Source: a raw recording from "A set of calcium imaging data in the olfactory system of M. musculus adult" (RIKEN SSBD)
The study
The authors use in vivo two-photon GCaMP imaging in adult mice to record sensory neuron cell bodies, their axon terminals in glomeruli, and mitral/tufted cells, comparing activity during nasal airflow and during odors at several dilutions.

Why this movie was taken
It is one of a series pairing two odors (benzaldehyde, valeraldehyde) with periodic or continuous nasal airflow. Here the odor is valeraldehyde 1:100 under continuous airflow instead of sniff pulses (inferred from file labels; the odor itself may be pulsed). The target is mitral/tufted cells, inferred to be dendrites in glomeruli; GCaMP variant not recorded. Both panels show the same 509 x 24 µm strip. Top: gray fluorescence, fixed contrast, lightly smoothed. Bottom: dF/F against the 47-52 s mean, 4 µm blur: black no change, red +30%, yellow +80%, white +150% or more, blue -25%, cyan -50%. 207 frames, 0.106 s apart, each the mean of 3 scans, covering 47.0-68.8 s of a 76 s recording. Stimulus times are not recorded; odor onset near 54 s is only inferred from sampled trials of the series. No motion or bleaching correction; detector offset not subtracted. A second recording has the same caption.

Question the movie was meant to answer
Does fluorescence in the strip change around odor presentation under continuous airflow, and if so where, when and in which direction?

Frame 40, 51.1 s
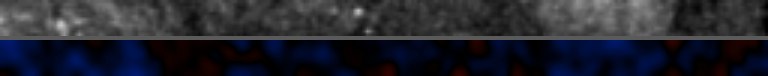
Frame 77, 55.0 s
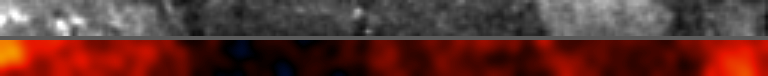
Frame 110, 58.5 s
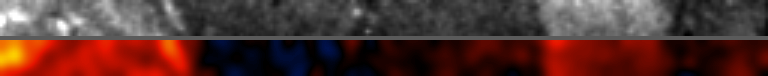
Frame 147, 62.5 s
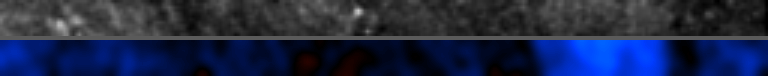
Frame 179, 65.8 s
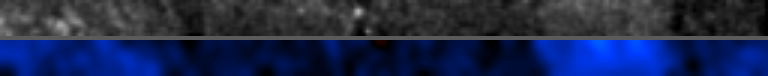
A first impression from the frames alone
One slanted process builds slowly, stays active between pulses and outlasts its neighbours. The process is barely distinct before odor, becomes a sharp oblique line by 55.7 s and stays raised in frames where the adjacent tufts are near baseline. At 60.7 and 61.3 s it is still raised while the domain beside it is already suppressed, returning near baseline at about 61.4 s. It behaves as a different compartment from the tufts: perhaps a primary dendrite integrating spikes, a dendrite of a neighbouring glomerulus, or a juxtaglomerular cell's process. Slower calcium clearance or dye-like buffering in a thicker dendrite would look similar. The cell type is a guess.

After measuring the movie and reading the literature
One thin process ignores its domain's stronger odor
At the edge of a domain of mouse olfactory-bulb dendrites that responds to both odors tested, one thin slanted process brightened strongly in 3 of 3 valeraldehyde movies but little or not at all in 3 of 3 benzaldehyde movies, so it does not simply copy its neighbors; which cell it belongs to is unknown.

What cannot be tested comes first. There is no z-stack, so the process cannot be traced; there is no single-pulse trial; and the benzaldehyde files (128-130) all precede the valeraldehyde files (132-135), so odor preference is confounded with time. Everything here concerns one process in one field.

The far-left domain is bordered by a dark gap, and beside the gap runs a thin oblique process. The first reader saw it brighten with valeraldehyde, stay bright between pulses and outlast its neighbors. In the main movie that is right: it rises about 90% and is still 40% above baseline at 60.6-61.5 s, when the domain is 30% below. It fluctuates as one oblique unit outside odor in 6 of 6 movies.

The reader could not separate a different cell from a dendrite that clears calcium slowly. The companion movies help. Above its local background the process rises by 155, 109 and 157 units with valeraldehyde, and by -24, -13 and +3 with benzaldehyde, or +1, +8 and +29 if the background is curved. The domain prefers benzaldehyde, 195-300 against 47-158. Every valeraldehyde movie exceeds every benzaldehyde movie in both halves of the process, and none of 106 misplaced templates gave as large a difference. One slowed copy of the domain fits all six movies poorly (R2 0.15-0.31); a gain per odor fits better (0.61-0.72). The process is therefore not just the domain with slow clearance, and the reader's 'different compartment' is supported as a functional statement.

Several measurements narrow the claim. The lag is 0.67 s in the main movie but about 0.2 s in the other two. After odor the process stays above its pre-odor level in only 1 of 3 valeraldehyde movies, so 'outlasts its neighbors' is not a stable trait. Locking to the pulses is clear only in the periodic valeraldehyde movie; in the main movie it does not exceed other frequencies. Raw brightness does rise with benzaldehyde (+19 to +84), though less than the left flank, and a small rhythm survives background correction in one benzaldehyde movie. A weak benzaldehyde response is possible.

Frame averaging and smoothing blur timing and mix neighbors, but would not create opposite preferences. Cell identity is untested: a neighboring glomerulus's dendrite, a differently tuned sister cell and a juxtaglomerular process all remain.

The source paper could not be read. The nearest opened paper, PMC5890244, already shows odor-dependent divergence among sister cells. What is left is one new example of a known kind. Next: trace the process to soma and tuft, and interleave both odors at several strengths.

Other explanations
1. Same activity as the tufts with slower clearance or buffering (about 4%). For: lag, tail, and filtered-domain fits to raw brightness within valeraldehyde movies of R2 0.73-0.83 at 0.2-0.8 s. Against: across six movies a shared gain and time constant fits R2 0.15 (linear), 0.20 (curved) or 0.31 (raw); a gain per odor fits 0.65, 0.61 or 0.72, with benzaldehyde gain -0.06, 0.04 or 0.15 and valeraldehyde gain 1.12, 0.99 or 1.44. The refuting experiment named by the reader, a single brief pulse, cannot be run. Slow kinetics may still add to the time course.

2. Responsiveness or plane changing over the session, with odor order mistaken for odor preference (about 15%). Not testable: benzaldehyde files are 128-130, valeraldehyde 132-135. Against: the ridge is present in all six; it was brightest at baseline in benzaldehyde movie 130 and still had no net response. Even so, it would remain unlike the domain within each movie.

3. Slow z movement during odor (about 2%). Against: visible before odor, stable in x-y, own fluctuations outside odor. Z was not measured.

4. Scattered light or out-of-focus neuropil (about 1% for the valeraldehyde response). Against: the domain is brighter with benzaldehyde. It probably does explain most of the raw benzaldehyde rise.

5. Background subtraction hiding a benzaldehyde response. Across backgrounds and widths valeraldehyde is 75-180 and benzaldehyde -27 to +38. A small response, largest in movie 128, is not excluded.

6. The late 61.3 s bump as a chance event: open. The tail exceeds pre-odor baseline in 1 of 3 movies, and other bumps follow odor (near 64.3 s).

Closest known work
Nearest: PMC5890244 (opened at passages): sister mitral/tufted cells of the M72 glomerulus give odor-dependent diverse excitatory and inhibitory responses. Same: cells sharing an input diverge depending on odor. Differs: spikes, known parent glomerulus. Left as new: only this example, a single process imaged beside a domain preferring the other odor, with parentage unknown.

PMC6597857 (opened at passages): artificial inhalation, two-photon GCaMP; sister tufted and periglomerular cells differ in time to peak and duration. Differs: somata, single inhalations.

PMC4219419 (opened at passages): nearby mitral cells can be uncorrelated and are more selective; it cites Dhawale 2010 and Kikuta 2013 (not opened) for distinct profiles within a glomerulus. Differs: somata.

PMC3578271 (opened at passages): juxtaglomerular cells show ON, OFF and inhibited responses, mostly within 20 µm of a co-tuned glomerulus. Differs: somata, usually sharing the parent glomerulus's odor.

PMC6175855 (opened at passages): fewer mitral cells and interneurons respond to optical than odor drive of a glomerulus. Differs: somata, one glomerulus.

PMC6325062 (abstract only): mitral primary dendrites connect to nearby glomeruli; bears only on rival identities.

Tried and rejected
One shared slowed copy of the domain: poor fit in three versions. Drift, duplicates and saturation at the ridge: not found. Search for the parent glomerulus by correlation: no consistent match; maximum r away 0.30-0.68 at varying positions. Shallow rhythm in the main movie: withdrawn, not above other frequencies. Tail as a repeatable offset response: rejected, 1 of 3 above baseline. Event decay from picked peaks: not used as evidence, because picking sharpens the average. Half-rise times in benzaldehyde movies: disregarded, no clear rise. Processing: frames average 3 scans, the gray panel is lightly smoothed, fixed in contrast and gamma-encoded. Averaging and smoothing limit timing to about 0.1 s and blend the ridge with its flanks; they cannot give opposite odor preferences at adjoining positions. The 47.0-68.8 s excerpt cannot show earlier history, and a 24 µm strip hides the soma and tuft.

